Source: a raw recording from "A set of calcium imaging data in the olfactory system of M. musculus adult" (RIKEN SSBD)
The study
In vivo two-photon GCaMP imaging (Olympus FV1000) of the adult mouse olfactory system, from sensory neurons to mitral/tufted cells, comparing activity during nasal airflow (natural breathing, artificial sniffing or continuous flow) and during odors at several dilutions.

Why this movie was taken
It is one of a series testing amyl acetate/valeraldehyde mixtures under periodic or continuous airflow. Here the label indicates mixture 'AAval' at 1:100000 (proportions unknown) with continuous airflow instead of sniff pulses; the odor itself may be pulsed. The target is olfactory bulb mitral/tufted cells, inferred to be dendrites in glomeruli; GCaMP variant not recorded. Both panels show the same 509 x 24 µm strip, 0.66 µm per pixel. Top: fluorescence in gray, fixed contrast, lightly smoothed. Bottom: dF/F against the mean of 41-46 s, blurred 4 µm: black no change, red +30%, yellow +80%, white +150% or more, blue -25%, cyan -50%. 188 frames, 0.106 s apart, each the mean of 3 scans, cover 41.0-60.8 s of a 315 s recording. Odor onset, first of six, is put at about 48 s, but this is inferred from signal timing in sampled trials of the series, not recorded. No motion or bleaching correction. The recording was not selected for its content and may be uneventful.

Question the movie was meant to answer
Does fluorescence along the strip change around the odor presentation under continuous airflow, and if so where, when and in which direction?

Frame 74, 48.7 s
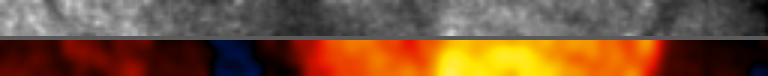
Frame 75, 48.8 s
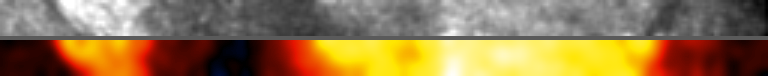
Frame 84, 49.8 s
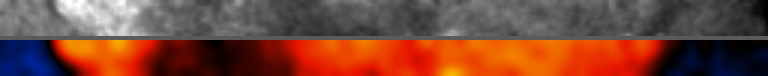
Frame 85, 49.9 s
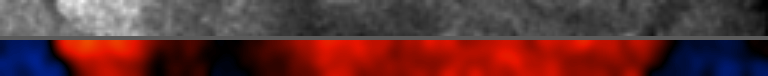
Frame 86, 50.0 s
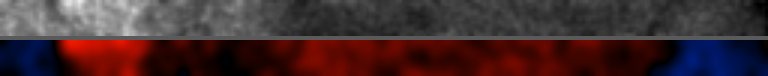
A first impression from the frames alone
Two response cycles about 0.6-0.7 s apart although airflow is labelled continuous. The territories peak near 48.9 s, trough near 49.3 s, peak near 49.6 s and then collapse, with nothing comparable before odor. The notes report a similar pair in a second continuous-flow recording, at a spacing close to the artificial sniff interval. Pulsed odor is the simplest explanation. Residual breathing, or inhibition that resets excited tufts, would be more interesting because the circuit or body would then supply the rhythm.

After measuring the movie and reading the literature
Paired odor responses match the sniff clock
In two of two recordings labelled as steady airflow, smell-processing glomeruli in one mouse bulb region respond to the first odor in two beats about 0.6 s apart, the artificial-sniff period of two sister recordings, most simply (but untested) because the odor itself came in two pulses.

The cause cannot be tested here: there is no odor-valve, odor-concentration or breathing trace, no blank trial and no block of inhibition. What follows separates what is seen from what is inferred.

Seen. In the continuous-flow movie the two large responding territories brighten at 48.9 s, dim at 49.3 s, brighten again at 49.55 s and return to baseline by about 50.2 s. The left territory does the same 0.05-0.10 s later, keeping a fading residue. Peak intervals are 0.625-0.634 s, with dips 22-28 baseline SD deep. Duplicate frames, shift, clipping and three-scan averaging do not account for this. The large territories show two beats in 4 of 4 movies. The left territory does so clearly in the 2 continuous movies, weakly in the 2 periodic ones. Only one of six presentations per recording is available.

The spacing is close to the equipment's clock. The second continuous movie gives 0.58-0.62 s, and the artificial sniff period in both periodic movies is 0.599 s. Before odor the sniff rhythm is within chance in 11 of 12 region tests in the continuous movies; the exception is about 8% of its periodic-movie size. The same test is positive in 12 of 12 in the periodic movies. So the flow label looks right, yet the response still beats near the sniff period.

Inferred. Odor most simply arrived as two pulses over steady air, about 85%. The dip falls as fast as the final offset in 4 of 4 measurements, the territories dip nearly together, and both beats share a spatial pattern.

Several measurements do not fit perfectly. In the main movie the interval is slightly long, 0.69-0.72 s between steepest rises. The second beat is 10-16% smaller under continuous flow but only 2-6% smaller in the large territories under periodic flow, and its rise is slower in all four movies. The trough is somewhat shallower under continuous flow. Adaptation, odor smearing or inhibition may contribute, so a circuit reset is unlikely but not excluded. Slow components near 1.1 Hz after odor in the main movie are unexplained but are not at the 0.6 s rate.

Mitral and tufted cells are already known to follow odor pulses at 2 and 20 Hz on near-constant flow (PMC9145232). Glomerular calcium follows odor plumes (PMC8127944), and continuous odorless flow evoked no slow rhythm in rats (PMC3027679). The probable source, Iwata and colleagues 2017, was not found, so its odor-delivery method is unverified. What remains is an ordinary example, in two continuous movies, useful mainly as a caution: steady airflow need not mean steady odor.

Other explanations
1. Steady odor of about 1 s with inhibition, receptor adaptation or rebound making the dip: about 8%. For: smaller and slower second beat; inhibition is reported to modulate M/T coupling to odor pulses (PMC9145232). Against: must land near the external sniff period in 2 of 2 continuous movies, and nearly together across territories. Not testable here.
2. Airflow pulse accompanying only the odor, or valve switching transients: about 4%. Against: nothing specific. Cycling throughout the trial is excluded by the flat baseline. A blank trial would be needed.
3. Residual nasal breathing: about 2%. Against: no consistent 1.0-4.5 Hz rhythm before odor in A, B or left. For: Conc_7 x 680-730 has a weak 1.67 Hz component (0.033), and the main-movie A, B and six-region mean show a slow component at about 1.09 Hz, the edge of the tested band, after odor (A 0.049 against a limit of 0.040), not at the 1.67 Hz rate.
4. Imaging or averaging artefact: about 1%. Three-scan averaging gives a 9.4 Hz rate, so a faster input could alias in principle, but each beat spans several smoothly varying frames and repeats in 4 of 4 movies. Excerpting hides the other five presentations but cannot create a dip.

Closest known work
Nearest opened: PMC9145232 (passages). Mouse mitral/tufted cells follow odor pulses at 2 and 20 Hz with approximately constant airflow during delivery; significant 2 Hz coupling in 29 of 70 cell-odor pairs, weaker for a square pulse. Same: pulsed odor gives pulsed M/T activity near this rate. Differs: electrophysiology, freely breathing animals, different odors. Left as new here: only a calcium-imaging example with amyl acetate/valeraldehyde under artificial steady flow, if the odor was pulsed.
PMC8127944 (opened, passages): glomerular M/T GCaMP follows odor plume fluctuations. Differs: awake, wide-field, natural plumes.
PMC3027679 (opened, passages): continuous odorless nasal airflow evokes no slow field-potential rhythm in 27 trials from 3 rats. Same: flat baseline. Differs: rat, no odor, electrophysiology.
PMC7378796 (opened, passages): cites Iwata 2017 for sniff locking and artificial nasal airflow, and gives GCaMP6f kinetics.
PMC12506969 (opened, passages): cites Iwata 2017 for sniff-driven mechanosensory oscillation.
PMC6596515, Wu et al. 2017: requested, not in the open collection.

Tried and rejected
Rhythm search at 1.0-4.5 Hz against AR(1) surrogates. Continuous movies at 1.67 Hz: 2 of 24 region tests (before and after odor) pass a pointwise 5% limit, both in Conc_7 (x 680-730 before odor, 0.033; B after odor, 0.022 against 0.020), about what chance gives; neither passes the band-wide limit. Other excesses over the band-wide limit: main movie x 215-260 before odor (1.09 Hz), A, B and the six-region mean after odor (1.09 Hz), and Conc_7 x 680-730 after odor (1.21 Hz). These are slow and unexplained and do not match 0.6 s.
A bump at 51.5 s (grey dF/F 0.23-0.26 in A and B) was considered as a later cycle; not pursued, since Conc_7 shows only about 0.1 nearby.
Two-pulse fits beat one boxcar (A rms 0.095 vs 0.461) but have more parameters, and the widths trade off with decay constants, so they are not relied on.
Peak-time differences between movies (about 0.20 s continuous, 0.17 s periodic) could reflect a free-running clock or trigger jitter; not used as evidence.

